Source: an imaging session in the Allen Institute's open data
# Interneurons that prefer a blank screen, and the one picture under which they rise

Eight familiar photographs were flashed at a mouse for an hour. Under one of them, 64% of the inhibitory neurons recorded in its primary visual cortex reached their highest sustained activity. That looks like a powerful stimulus, yet most of the cells it favoured also rose when a picture was skipped, and stayed active for minutes when the screen went blank. The likeliest reading is that pictures hold down about half of the interneurons in the upper cortex. This one still pushes them down at each flash, but over several seconds they climb part of the way to their blank-screen level.

The session has a second peculiarity. The mouse ignored its task for 21 minutes and then abruptly began to work. The response of these interneurons to a skipped picture had already grown by more than half by then.

## The circuit and the experiment

Cortical inhibition comes from several families of cells. Parvalbumin cells inhibit the bodies of excitatory neurons, and somatostatin cells inhibit their dendrites. VIP cells mainly inhibit other interneurons. Layer 1, just under the surface, holds further types, including neurogliaform cells. The families also restrain each other. VIP and somatostatin cells are mutual antagonists that prefer weak and strong visual contrast respectively (Millman and colleagues, eLife, 2020).

In this five-month-old female mouse, inhibitory neurons of all families carried the calcium indicator jGCaMP8s. A two-photon microscope followed a patch 400 µm wide at eight depths, from 36 to 282 µm, about 9.5 times a second. It yielded 508 usable cells, counting once those that appeared at two depths. Activity is given here as a percentage change in a cell's brightness, after allowing for the glow of surrounding fibres. The families cannot be told apart in these images, so every assignment of cell type below is a guess.

A picture appeared for a quarter of a second every three quarters of a second, with grey in between. It repeated for a while and then changed, and a lick after the change earned water. About one flash in 26 was skipped. Five minutes of blank grey screen came before and after the task, and a 30-second film, shown ten times, closed the session. The mouse stood on a wheel but seldom ran, exceeding 5 cm/s for only 6% of the task.

## More than half of the cells climb when a picture is skipped

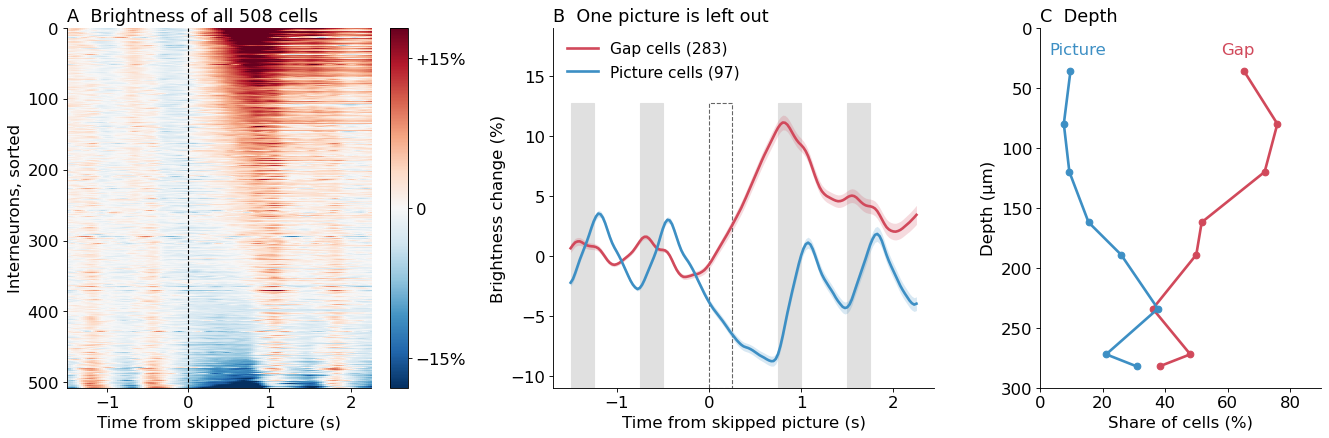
A skipped picture spread the population along a continuum (panels A and B; grey bars mark the pictures). Of the 508 cells, 283 (56%) brightened, by a median of 7%. I call them gap cells. Another 97 (19%) dimmed, by a median of 5%, as they lost their usual drive. I call them picture cells. The remaining quarter did neither reliably. Each cell's response was highly repeatable, with a correlation across cells of 0.95 between alternate skips.

The balance shifted with depth (panel C). In the upper 120 µm, 71% of the cells were gap cells and 9% were picture cells. At 234 µm and below, the shares were 40% and 30%.

The two groups took turns in every ordinary cycle. Picture cells began rising within about 50 ms of a flash and peaked at 0.31 s, just after it ended. Superficial gap cells peaked at about 0.06 s, fell to a low at 0.46 s, and then started climbing again. Their climb thus began about 0.3 s before the next picture was due. If that picture failed to come, the climb steepened and continued until the following one cut it off. Deeper gap cells were hybrids, with a second peak at 0.29 s in response to the picture itself.

Movement did not produce the climb. Gap cells still rose by 7% on the 53 skips when the mouse was still and not licking. Nor was it stray light from surrounding fibres, which brightened less than half as much as the cell bodies.

Such ramps are known in VIP cells during this task (Garrett and colleagues, eLife, 2020). Electrical recordings show cortical firing ramping straight through the moment of the missing picture, probably in several cell types (Nitzan and Buzsáki, Science Advances, 2025). What this session adds is how widespread the ramp is among interneurons. It included 47 of the 72 cells at 36 µm, well inside layer 1, where VIP cells are a minority. The simplest mechanism is recovery from a suppression that each picture renews.

## The same cells stay up on a blank screen

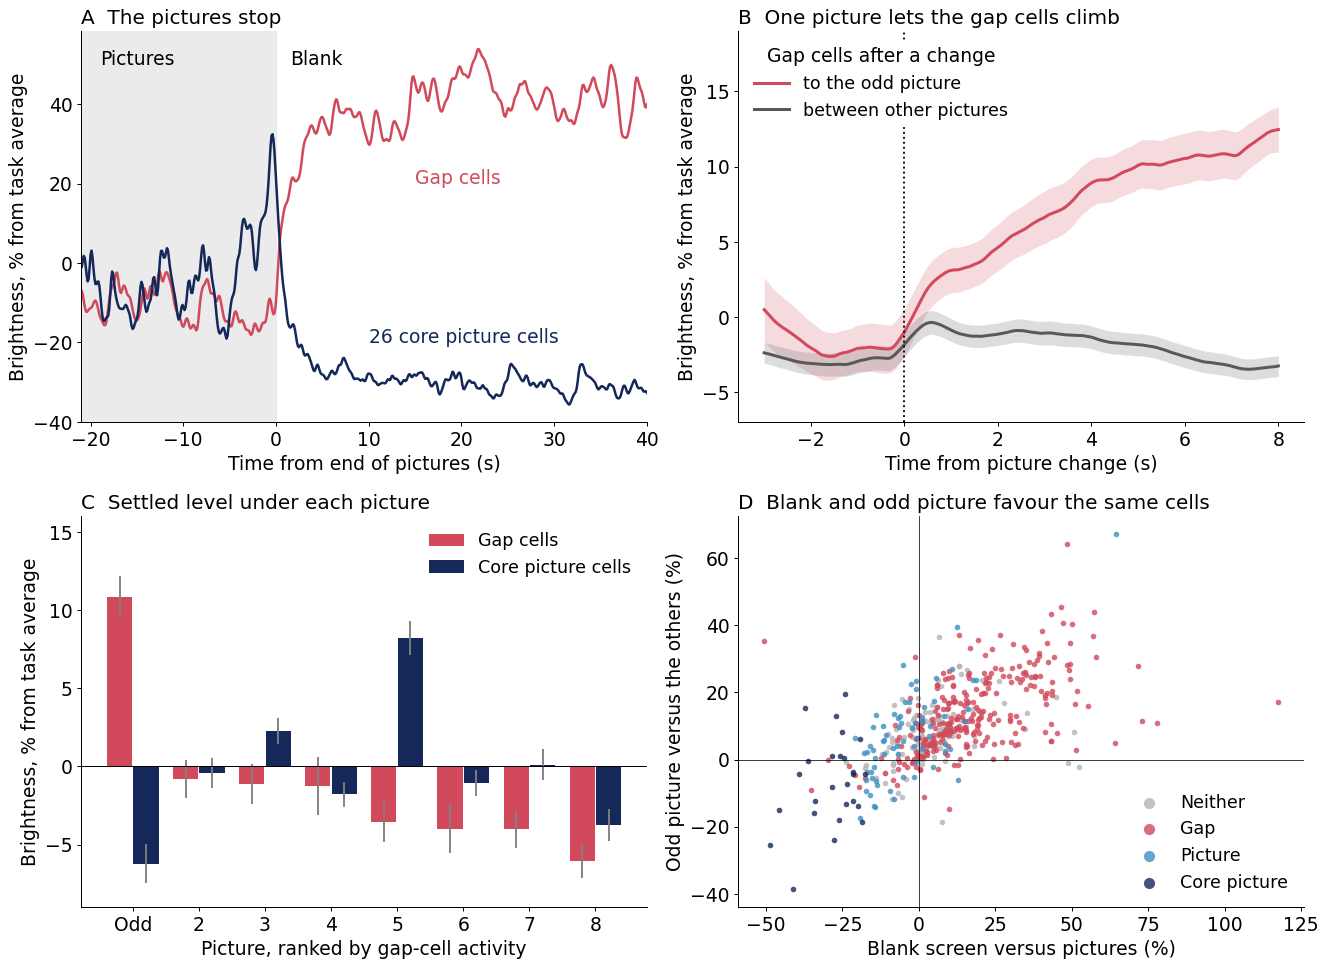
A cell that signals a broken expectation should fall quiet once no picture is expected. Most gap cells did not. When the pictures ended, they climbed to about 40% above their task average and were still 18% above it some four minutes later (panel A shows the start). Over the whole final blank, the median gap cell was 19% brighter than in the preceding five minutes of pictures.

They also preferred the first blank, before any picture had been shown that day, by a median of 7%. In all, 198 of the 283 gap cells were brighter in both blanks than in the adjoining stretch of task, against fewer than a tenth of the picture cells. Across all cells, the response to a single skipped flash predicted the response to five minutes of grey, with a rank correlation of 0.64. Slow fading or drift of the image cannot easily explain this, because one blank preceded the pictures and the other followed them. The mouse moved about as much in the blanks as in the task.

A skipped picture therefore seems mostly to uncover the first second of a return to the blank-screen state. Compared with a repeat, a change of picture briefly raised 411 of the 508 cells, including 222 gap cells, and reliably lowered none. In most gap cells this may be only weaker suppression, since just a fifth of them rose more after a change than after no picture at all. That minority probably receives visual excitation as well.

## One picture acts partly like no picture

From the sixth flash of a run onward, 324 cells were most active under the same photograph, which I call the odd picture. No other picture was the favourite of more than 46 cells. The preference was as common while the mouse idled (307 cells) as while it worked (301), and the mouse moved no more under this picture than under the rest.

Its first flash was unremarkable. The population rose by 4.0%, within the range of 3.3 to 5.8% for the other seven. The difference accumulated with repetition (panel B). Gap cells stood at most 2 percentage points above their usual level on the first flash, 7 on the fourth and 16 on the eleventh, 7.5 seconds in. Nearly all 32 runs of the odd picture left them higher than the median run of the other pictures. They were low under each of the other seven (panel C).

The more a cell preferred the blank screen, the more it preferred the odd picture (panel D; rank correlation again 0.64). For the other pictures, this correlation lay between −0.42 and 0.04. The resemblance was incomplete, though. Most picture cells dimmed on the blank screen, yet 62% of them were brighter under the odd picture than under the others.

Nor did the odd picture stop suppressing. Each of its flashes pushed superficial gap cells down by about 3%, as the other pictures did. Skipping it, which happened 24 times, released nearly the usual climb (about 8% against 9%). The slow rise rode underneath an intact flash-by-flash rhythm.

My guess is that the odd picture has little contrast in the part of the scene that this patch of cortex sees, and so favours gap cells as faint gratings favour VIP cells. The photographs were not available to check this. Whatever the cause, the identity of the picture set the level of inhibitory activity over many seconds, although slow clearance of calcium may lengthen the build-up.

## Twenty-six cells are candidates for the source of suppression

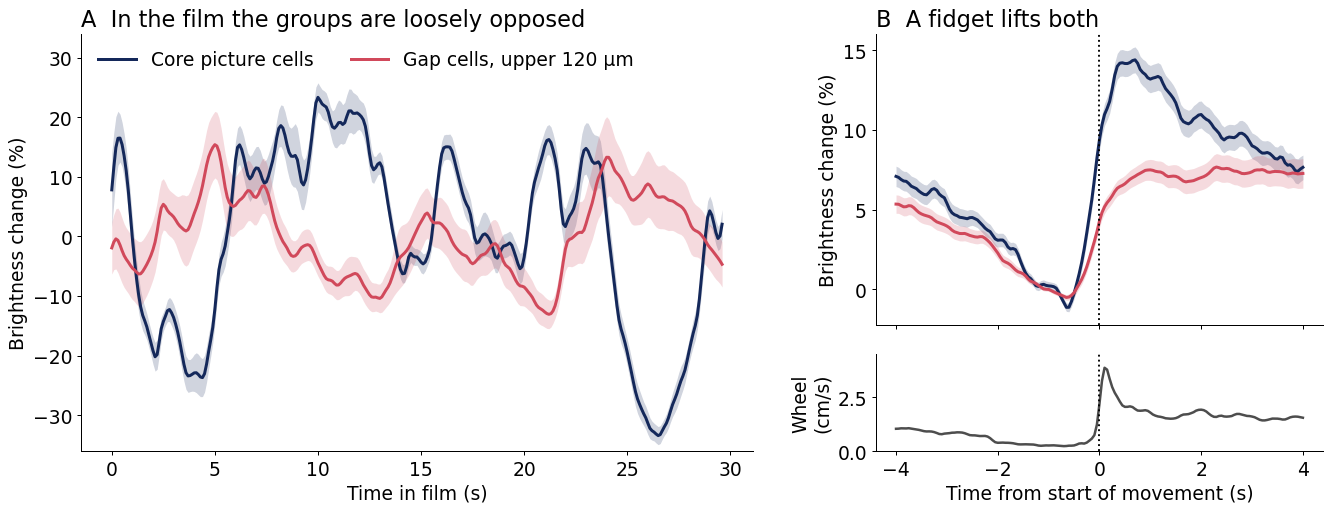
A small core of 26 picture cells, 5% of the population, dimmed by more than 15% in both blanks. Twenty of them lay at 162 µm or deeper. They also went against the crowd under the odd picture, which left them 7 points lower than the other pictures did.

Core cells followed the film with great fidelity: their responses in alternate showings correlated at a median of 0.90, against 0.49 for gap cells. When the core cells were low, the superficial gap cells tended to be high (panel A). The two average time courses correlated at about −0.5. Deep gap cells showed no such opposition (−0.05).

Core cells behave as somatostatin cells would be expected to, though parvalbumin cells might do the same. Somatostatin cells inhibit VIP cells, and in auditory cortex they tightly control the sensory responses of layer 1 interneurons (Abs and colleagues, Neuron, 2018). A few such cells, with axons rising toward the surface, could hold down a much larger and mixed population above them.

Much evidence goes against so simple a circuit. Among the seven ordinary pictures, those that drove the core cells harder did not push the gap cells lower. The opposition in the film rests on one short clip and was borderline against chance. The gap cells' largest rise, 21 to 24 seconds in, came before the core cells' deepest fall. Without the allowance for surrounding fibres, the film correlation shrank to −0.2 and the dip under the odd picture to 2 points. The core cells may be one source of suppression among several, or both groups may be following changes in the excitatory neurons, which were not recorded.

## A fidget lifts nearly every cell

Vision pushed the groups apart, but movement pushed them together (panel B). During a few seconds of stillness the whole population sagged. With a small shuffle, typically about 2 cm of wheel travel, it recovered within a second. Across 278 such movements, 472 cells (93%) brightened and hardly any dimmed. Gap cells rose by 7% and core cells by 12%. For the average interneuron, the step of 8% was about twice its response to a change of picture. If anything, the cells led the wheel, by 0.1 to 0.3 s.

The step was just as large for the 60 movements that fell well clear of any lick, change or skip. A shift of the brain under the microscope is an unlikely cause, since that should brighten some cells and dim others. The surrounding fibres brightened almost as much as the cells, but three quarters of the cells still rose with that glow subtracted in full.

This common signal was strong enough to hide the visual antagonism. Over the task, the slow fluctuations of gap cells and picture cells were positively correlated, at 0.64. The probable cause is arousal, acting through neuromodulators and a general rise in excitation, although pupil size was not available to confirm it. Interneuron subtypes are known to differ in how arousal affects them, and some prefer rest (Bugeon and colleagues, Nature, 2022). Cells that preferred stillness were scarce here on this time scale of seconds.

The coupling may not be fixed. Movements lifted the population by 7% in the first blank, but by only about 1% in the last. Each figure rests on fewer than 30 movements, and the later movements were half the size. The cells may also have had less room to rise.

## Cells keep their partners without a stimulus

On the blank screen the interneurons were less synchronised. The average pair correlated at 0.13 in the first blank and 0.15 in the second, against 0.23 to 0.35 in every five-minute stretch of the task.

Their second-to-second partnerships nevertheless persisted. Leaving aside the fluctuation common to all cells, the pattern of who varied with whom in each blank matched the pattern in the task, with correlations of 0.51 and 0.56. Shuffling cells within each depth gave about 0.03. The match held for cells at different depths and more than 100 µm apart, so shared light does not explain it.

Superficial gap cells fluctuated together in both blanks (0.20 to 0.28 per pair). Core cells, once settled at their dim level, did so in the first (0.24) but no more than an average pair in the second (0.14). Pairs drawn from across the two groups were unrelated, with no sign of a seesaw. Shared picture preferences predicted the blank-screen partnerships only weakly (below 0.2). The partnerships therefore look like standing features of the circuit, probably reflecting cell type and common input. Moment-to-moment opposition between the groups appears only when there is something to see.

## The climb grew before the mouse began to work

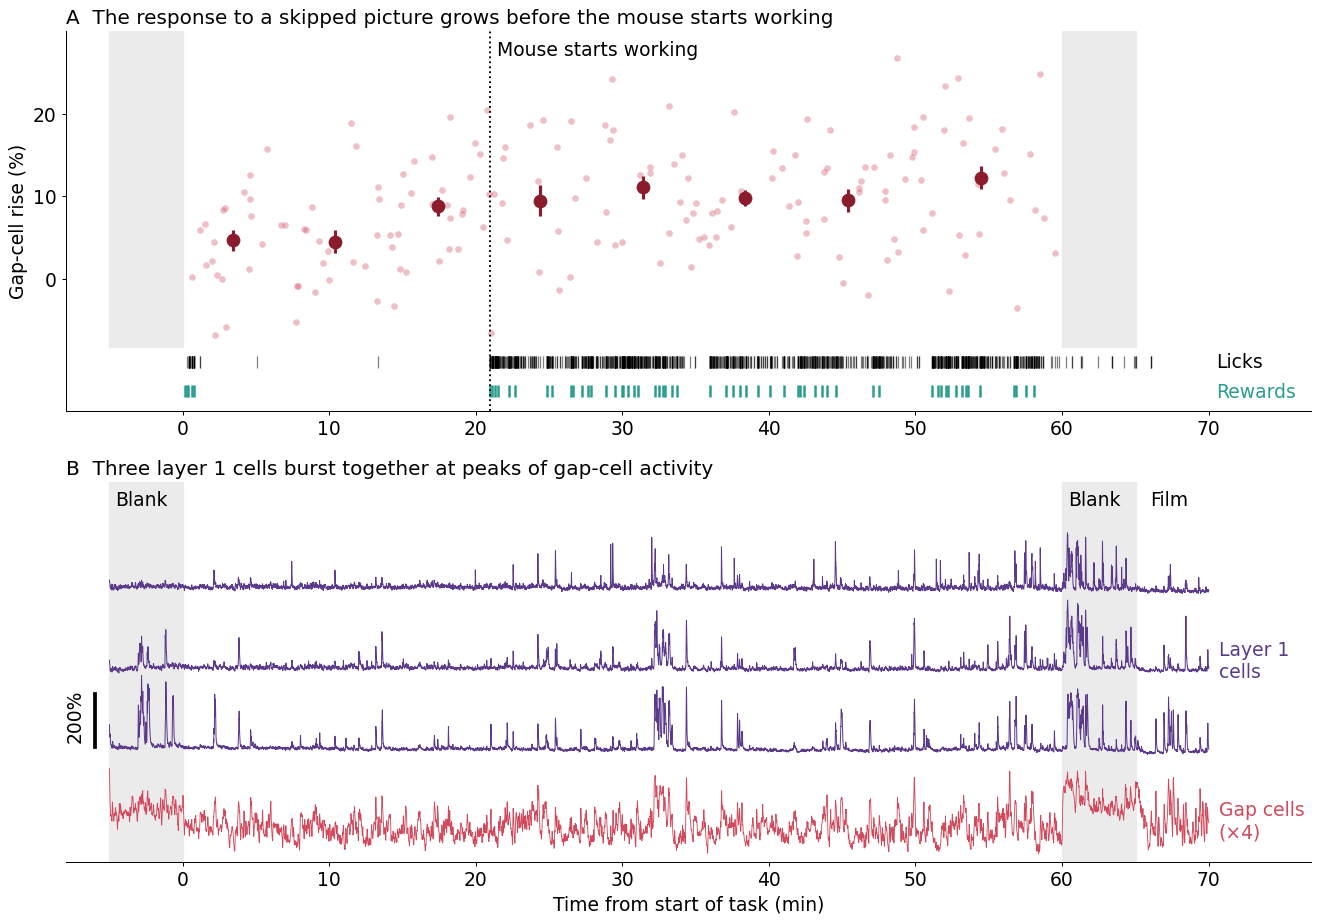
After a few free drops of water, the mouse let 114 consecutive changes pass. From minute 21 it licked often and caught 57 of 141 changes (40%), while also licking at 16% of comparable repeats. Its performance was modest but above chance.

The gap cells' response to a skipped picture averaged 6.3% in the idle period and 10.6% afterwards, and 90% of gap cells shared in the increase. It is tempting to credit engagement, but the timing disagrees (panel A). The response was 4.6% in the first 14 minutes. It reached 8.8% in the next seven, during which the mouse did not lick at all, and was 9.5% in the first seven minutes of work. No step at the start of work could be separated from the gradual trend.

The growth was specific to the gap cells. The average dip in picture cells stayed between 7 and 8% throughout. Growth also appeared at the deepest levels, where the focus drifted by only 3 µm. Some of the later increase reflects longer runs of the same picture, because premature licks postponed changes. Within the working period, the climb averaged about 10% in the first ten flashes of a run and 13% after twenty or more.

No cell was reliably more active in the seconds after a rewarded change than after a missed one, and about a dozen were less active. The mouse moved 70% more after misses, however, which could mask a response to reward. Picture cells responded about as much to changes ignored in the idle period (4.7%) as to changes caught later (4.1%), and more to those missed while working (about 7%), perhaps because of that movement.

One guess is that a slow change of internal state first made the gap cells more excitable and later brought the mouse to work. Another is that repeated stimulation gradually strengthened their rebound. A single transition in one mouse cannot separate these.

## A few layer 1 cells burst at the peaks

Most of the interneurons varied continuously, but some were nearly flat between large bursts. Of the 30 most burst-prone cells, 24 lay at the two shallowest depths, which held only 30% of the population.

Three striking examples, more closely synchronised than most, sat at 36 µm, 90 to 160 µm apart (panel B). Each produced only 38 to 56 bursts in 75 minutes. A typical burst raised the cell's brightness by 130 to 150% and lasted two to three seconds. Between 51 and 84% of each cell's bursts came within two seconds of a burst in one of the other two, where chance would give 10% or less.

These cells behaved as though they had a high threshold for whatever drives the gap cells. Of their 135 bursts, 92% occurred while the gap cells were in the top fifth of their range. The blanks took up 13% of the session but held a third of the bursts. Walking made bursts more likely, although most bursts in the task came without it.

Another cell at the same depth behaved like a switch. It was 93% brighter in the first blank and 142% brighter in the second than in the adjoining task, the strongest preference for grey in the population, and it held a plateau through each.

Layer 1 interneurons can impose long-lasting inhibition on the distal dendrites of excitatory neurons (Abs and colleagues, 2018). If the bursting cells are of that kind, those dendrites receive rare, coordinated pulses of extra inhibition when arousal is high or visual suppression lifts. That remains a guess. What this session shows is that, in the top 120 µm of this patch of cortex, a pause in the pictures activated about eight interneurons for every one that it quietened.

